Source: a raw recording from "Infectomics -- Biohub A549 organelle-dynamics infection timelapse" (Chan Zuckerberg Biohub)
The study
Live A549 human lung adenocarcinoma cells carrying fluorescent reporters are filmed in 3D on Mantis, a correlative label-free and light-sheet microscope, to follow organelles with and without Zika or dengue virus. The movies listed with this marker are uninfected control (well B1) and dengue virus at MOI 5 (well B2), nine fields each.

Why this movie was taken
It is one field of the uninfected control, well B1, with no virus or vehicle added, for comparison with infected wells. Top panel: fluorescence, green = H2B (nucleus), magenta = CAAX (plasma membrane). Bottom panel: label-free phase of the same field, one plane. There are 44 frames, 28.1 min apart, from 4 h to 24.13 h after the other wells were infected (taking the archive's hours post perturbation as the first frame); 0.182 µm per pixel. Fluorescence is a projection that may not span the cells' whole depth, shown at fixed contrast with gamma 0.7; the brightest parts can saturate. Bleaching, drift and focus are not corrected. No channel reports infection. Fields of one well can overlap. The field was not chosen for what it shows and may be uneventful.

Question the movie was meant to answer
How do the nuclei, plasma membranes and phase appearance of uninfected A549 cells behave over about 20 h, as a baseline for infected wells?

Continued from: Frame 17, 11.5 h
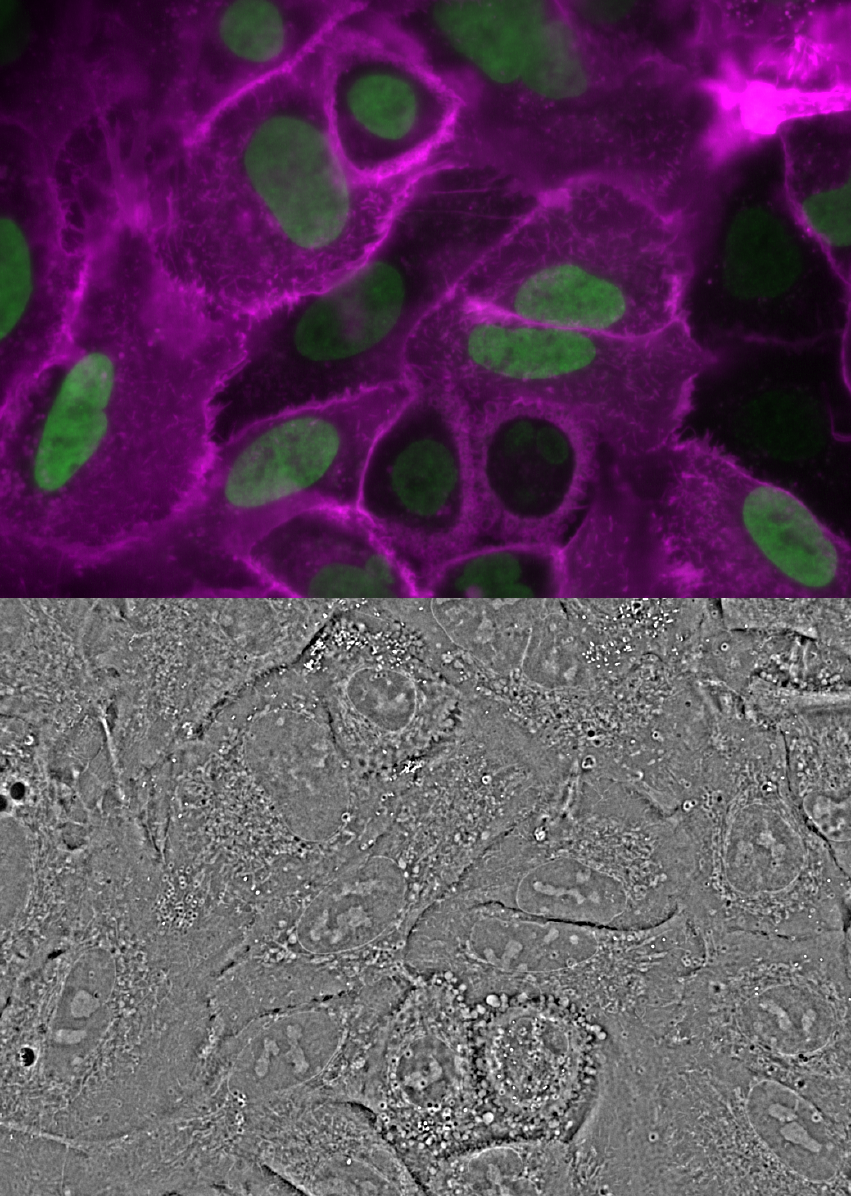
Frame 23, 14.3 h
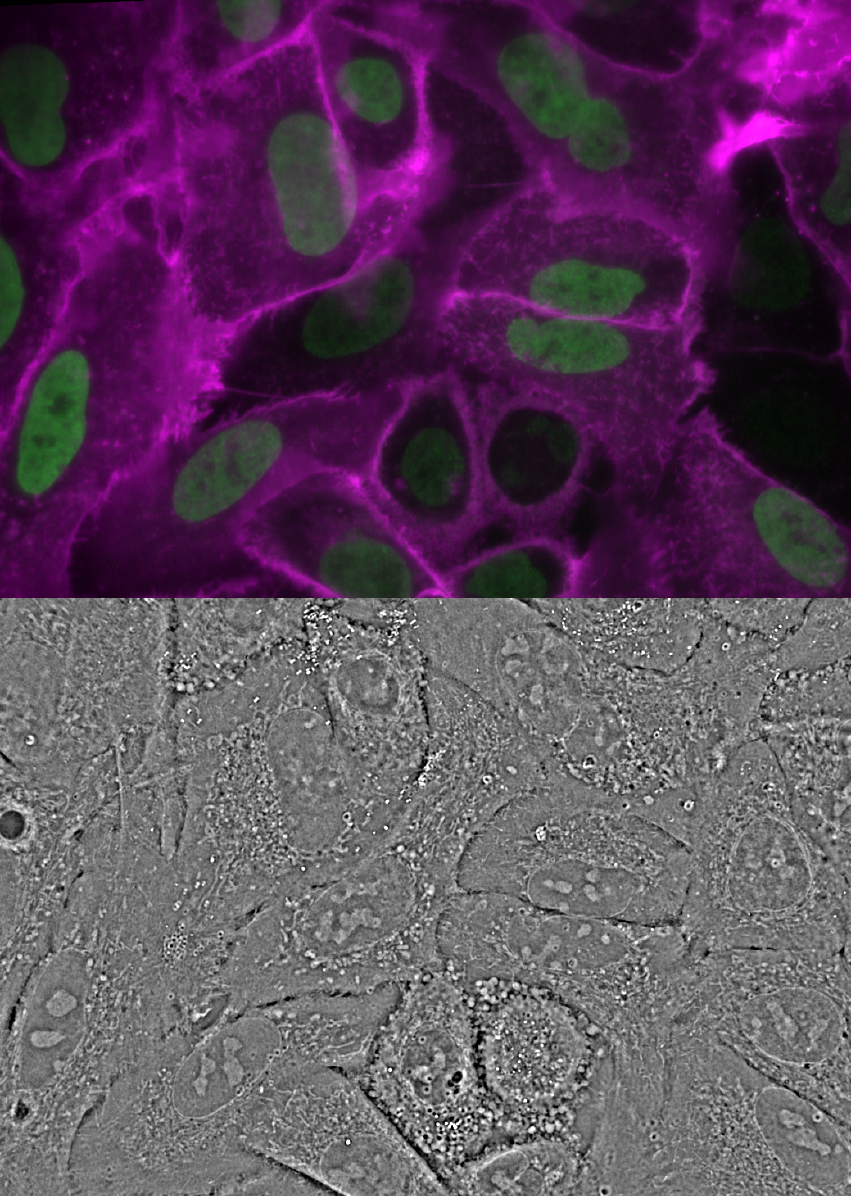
Neighbouring cells keep pulling on shared contacts, and the sheet changes shape without any visible division. The large migrating cell loses its scalloped, convex lower margin. From about 12.9 h its CAAX edge straightens toward the cell on its far side, probably an actomyosin-tensioned edge anchored at that contact. Its nucleus becomes slightly narrower under a CAAX-rich fold beside the round-nucleated neighbour, but without a new dent, so renewed compression is only a possibility. The facing neighbour keeps a ragged, fibre-edged margin, consistent with ongoing adhesion turnover.

The apposed nuclei keep their shared CAAX boundary.

The failed division near the top now shows its outcome: two sister nuclei in one cell, fully in view from about 12.9 h and joined at a narrow waist. One covers about 230 µm² and the other 105-120 µm², and the larger carries roughly twice the H2B signal or more. The chromatin was probably shared unequally, although the projection may miss part of either nucleus.

The granular neighbour acquires a brighter CAAX spot beside its intact nucleus, possibly internalised membrane. The cell with separate chromatin bodies stays granular and uncollapsed; its H2B fades broadly in step with its neighbour's, so death remains unproven.

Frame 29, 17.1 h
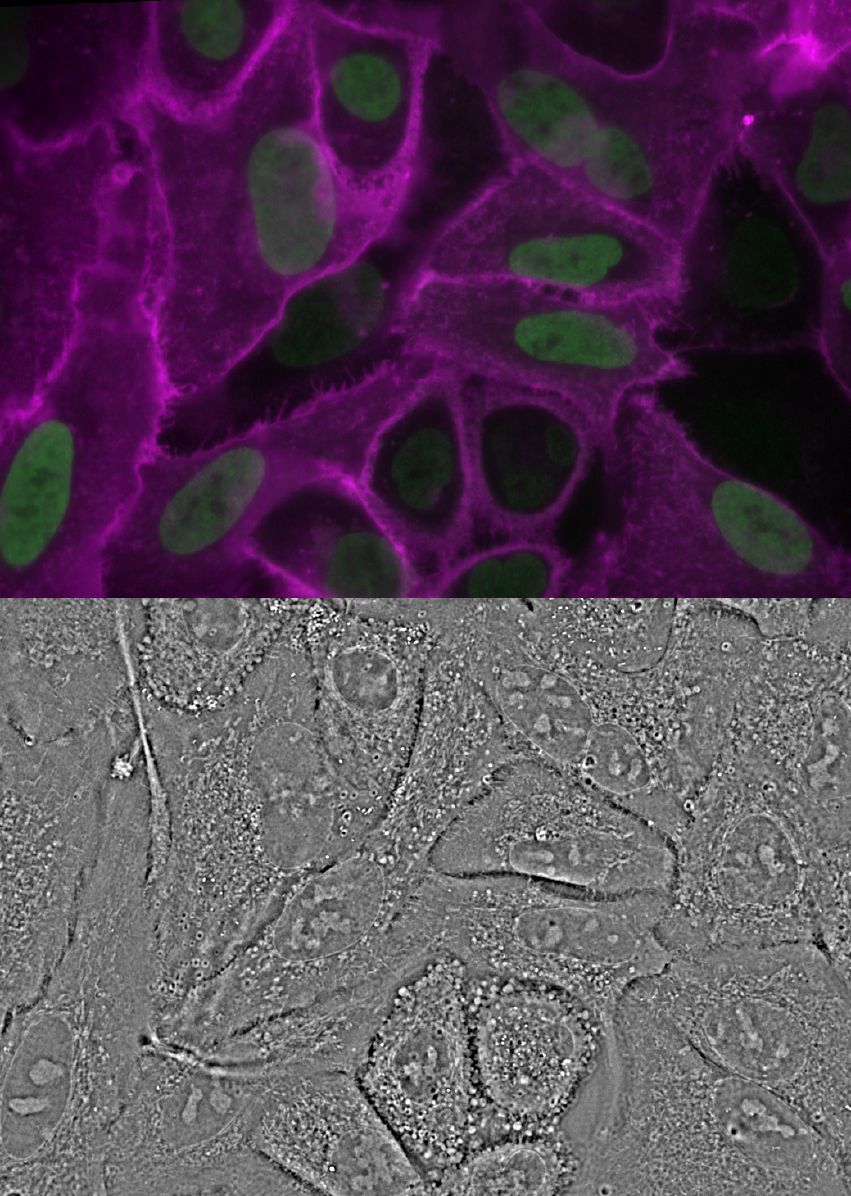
The contact between the large cell and its far-side neighbour is being rebuilt, probably as one cell retracts and the other advances. The neighbour's broad, fibre-edged CAAX front narrows to a thin margin, mostly after 15.7 h, while its nucleus moves away. The large cell extends its edge into that side, narrowing the visible wedge of the weakly labelled cell. A straight, high-contrast phase ridge sharpens along the neighbour's margin, perhaps a thickened or tensioned edge. The CAAX fold over the large cell's nucleus withdraws, yet the nucleus stays just as narrow, so that fold was probably not what shaped it.

The apposed cells separate their nuclei after about 15.7 h, and a dark slit in phase now marks the upper cell's margin, suggesting that their contact is loosening.

The sister nuclei at the top keep distinct outlines within one CAAX boundary, so the binucleate state left by the failed division is stable over hours. The granular neighbour loses a dark phase inclusion by 15.7 h, and its CAAX spot fades. The compact cell remains granular and uncollapsed, and still holds several separate, faint H2B bodies around a CAAX-free interior. No division is visible.

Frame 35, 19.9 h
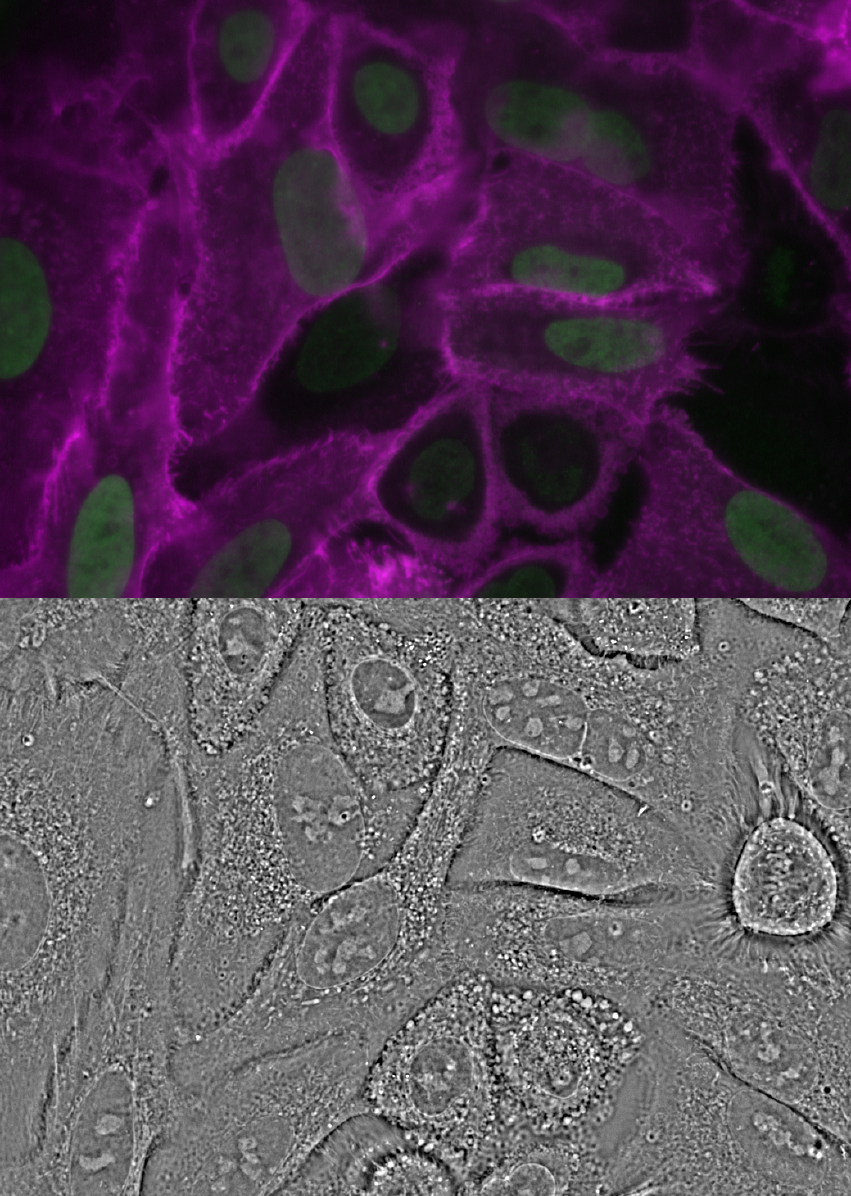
Several cells have entered mitosis, the first since the opening hours. The weakly labelled cell beyond the apposed pair rounds between 19.4 and 19.9 h. Phase shows a sharp sphere ringed by radial fibres, its nuclear outline lost, and its H2B is gathered into a compact bar, a metaphase plate seen edge-on. The cell beneath the granular neighbour pulls in between 19.0 and 19.4 h, leaving CAAX fibres across its former footprint, and shows a bright condensed H2B spot at the field edge; by 19.9 h bright ruffles replace the fibres and no chromatin is resolved, perhaps because it is raised above the sampled depth. A cell at the top edge is also drawing in its margin. Known mitotic rounding combines cortical actomyosin tension with osmotic pressure, while retraction fibres keep the cell anchored.

The upper apposed cell straightens its margins into an angular shape, suggesting tension between anchored corners. The compact cell still holds separate faint H2B bodies, one a crescent with an envelope-like phase outline, and is uncollapsed, weakening a degeneration reading. Its H2B has dimmed no more than its neighbour's.

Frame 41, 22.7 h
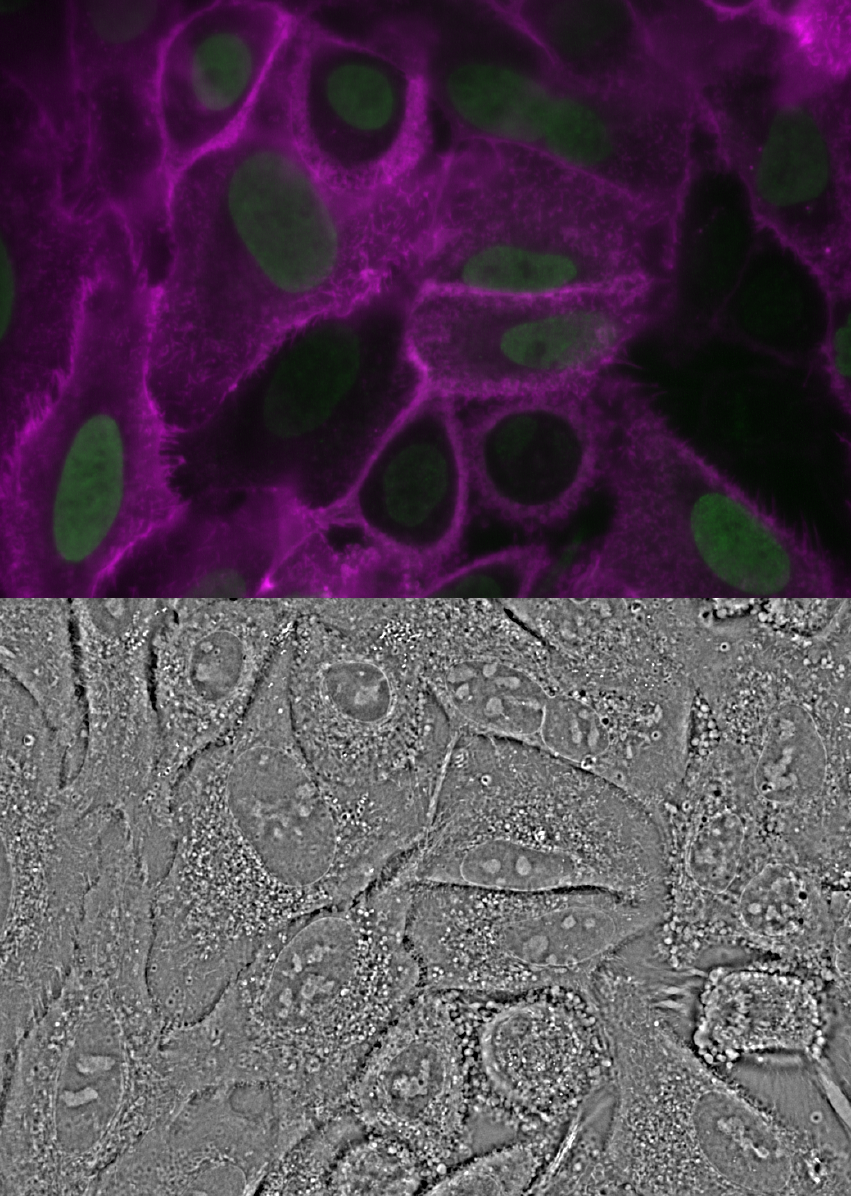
The weakly labelled cell beyond the apposed pair has completed mitosis. By 20.4 h its metaphase plate has split into two separate H2B masses, and its sphere has become two strongly blebbing bodies. In other cells, such blebs appear during cytokinesis, when actomyosin pressure pushes membrane off weak cortex. The bodies flatten by 20.9-21.3 h, nucleoli reappear by 21.3 h, and a fine CAAX boundary then runs between two daughters respreading in G1. No chromatin thread is seen between them.

A second weakly labelled cell beside them rounds by 22.3 h with scattered, condensed H2B, as in prometaphase. By 22.7 h it is boxy, blebbing and tethered by fibres, with one off-centre chromatin bar: a metaphase plate, or one of two anaphase sets. The rounded cell beneath the granular neighbour shows condensed H2B clumps at 20.9-22.3 h, supporting mitosis, but no division is seen after about three hours. The top-edge cell rounds by 20.4 h and flattens again by 20.9 h; a nucleus with several nucleoli then enters view, so it probably divided too.

The CAAX-labelled cell below the dark wedge withdraws, mostly after 20.9 h, and the large cell's margin becomes fibrous, exposing more of the weakly labelled cell there. The compact cell persists.

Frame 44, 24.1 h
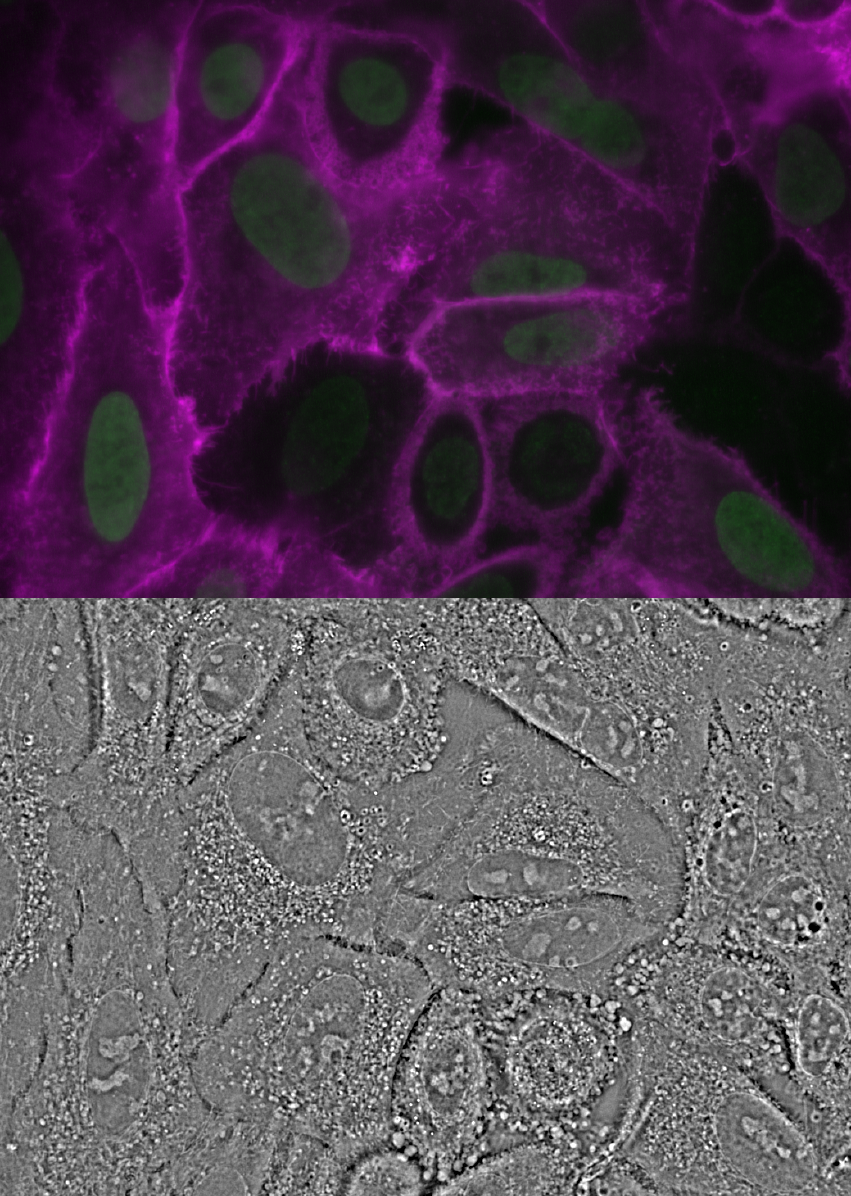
The second weakly labelled cell has divided, so its boxy shape at 22.7 h belonged to late metaphase or anaphase. By 23.2 h its compact body gives way to two flattening, blebbed ones, each with diffuse H2B; by 23.7-24.1 h phase shows two nuclei with nucleoli. The daughters are respreading, and the nuclear envelope and nucleoli have re-formed on exit into G1. The rounded cell beneath the granular neighbour remains undivided at the field edge.

The granular neighbour withdraws its corners, mostly between 23.2 and 23.7 h, becoming oval and trailing a CAAX strand, likely as contractility overcomes adhesion. Its withdrawal and the CAAX-labelled cell's retreat below expose more of the weakly labelled cell. A smooth, CAAX-dark gap also opens between the round-nucleated neighbour and the binucleate cell, probably bare substrate.

The compact cell still holds separate, faint H2B bodies around its CAAX-free interior, so its abnormal nuclear form has lasted 20 h without collapse. This uninfected baseline thus includes two divisions followed to two daughter cells, at least one failed division that left a binucleate cell, continual contact turnover and no clear apoptosis.

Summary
A549 cells form a living sheet by balancing adhesion against actomyosin contractility, and they interrupt this state briefly to round up and divide. The first division failed. A cell probably in prometaphase at 4.0 h had separated its chromatin by 4.9 h, but an H2B-labelled bridge joined the two nuclei. The bridge persisted as the nuclei decondensed, shortened by 7.3 h, and the nuclei met by 7.7 h with no CAAX boundary between them. They stayed together in one binucleate cell to 24.1 h. From about 5 to 19 h no new mitosis was visible. Cells migrated, left taut fibres at their rear (5.9 h) that were gradually released, and repeatedly stretched, broke and rebuilt contacts.

Normal divisions came late. A weakly labelled cell was in metaphase at 19.9 h, had two chromatin masses at 20.4 h and two nuclei with nucleoli by 21.3 h. Its neighbour rounded by 22.3 h and showed two nuclei by 23.7-24.1 h. A cell at the top edge probably divided at 20.4-20.9 h. Another rounded at 19.4 h with condensed chromatin but was not seen to divide. No cell showed clear apoptosis.

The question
Partly answered. In this field, most uninfected nuclei stayed smooth, with distinct nucleoli, while changing position and shape (4.0, 9.6, 17.1 and 24.1 h). CAAX-marked membranes ruffled, retracted and remade contacts throughout (5.9, 9.6 and 17.1 h). Phase showed persistent nuclear outlines and granular cytoplasm, plus mitotic rounding and respreading (4.0-5.9 and 19.9-24.1 h). Thus blebs, rounding, granules, chromatin bridges, binucleation and separate nuclear bodies can occur without added virus. One unselected field cannot give reliable rates, and there is no infected comparison here. H2B and CAAX dimmed broadly; without bleaching or focus correction, that cannot be read as falling reporter expression.

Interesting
1. A chromatin bridge preceded a failed division (4.9-7.7 h), leaving sister nuclei of about 230 and 105-120 µm² at 12.9-14.3 h, with roughly a two-fold or greater difference in H2B signal. Unresolved bridges are known to cause cytokinesis failure (PMC8160109). Confidence is high in the bridge and the binucleate outcome, moderate in unequal segregation because the projection may miss depth, and low in what caused the bridge. Full z-stacks with midbody and Aurora B reporters would help.

2. The compact cell kept several separate H2B bodies from 4.0 to 24.1 h and survived, fading broadly in step with its neighbour. It may be micronucleated or have one lobed nucleus whose connections lie out of view; an earlier failed mitosis could explain it. Confidence is high in survival, low in cause. Lamin and DNA-damage markers would help.

3. Two adjacent, weakly labelled cells divided within about three hours of each other. They could be sisters with similar cell-cycle timing, or a coincidence. Confidence is high in the divisions, low in kinship. Earlier lineage tracking and a FUCCI cell-cycle reporter across many fields could distinguish these.

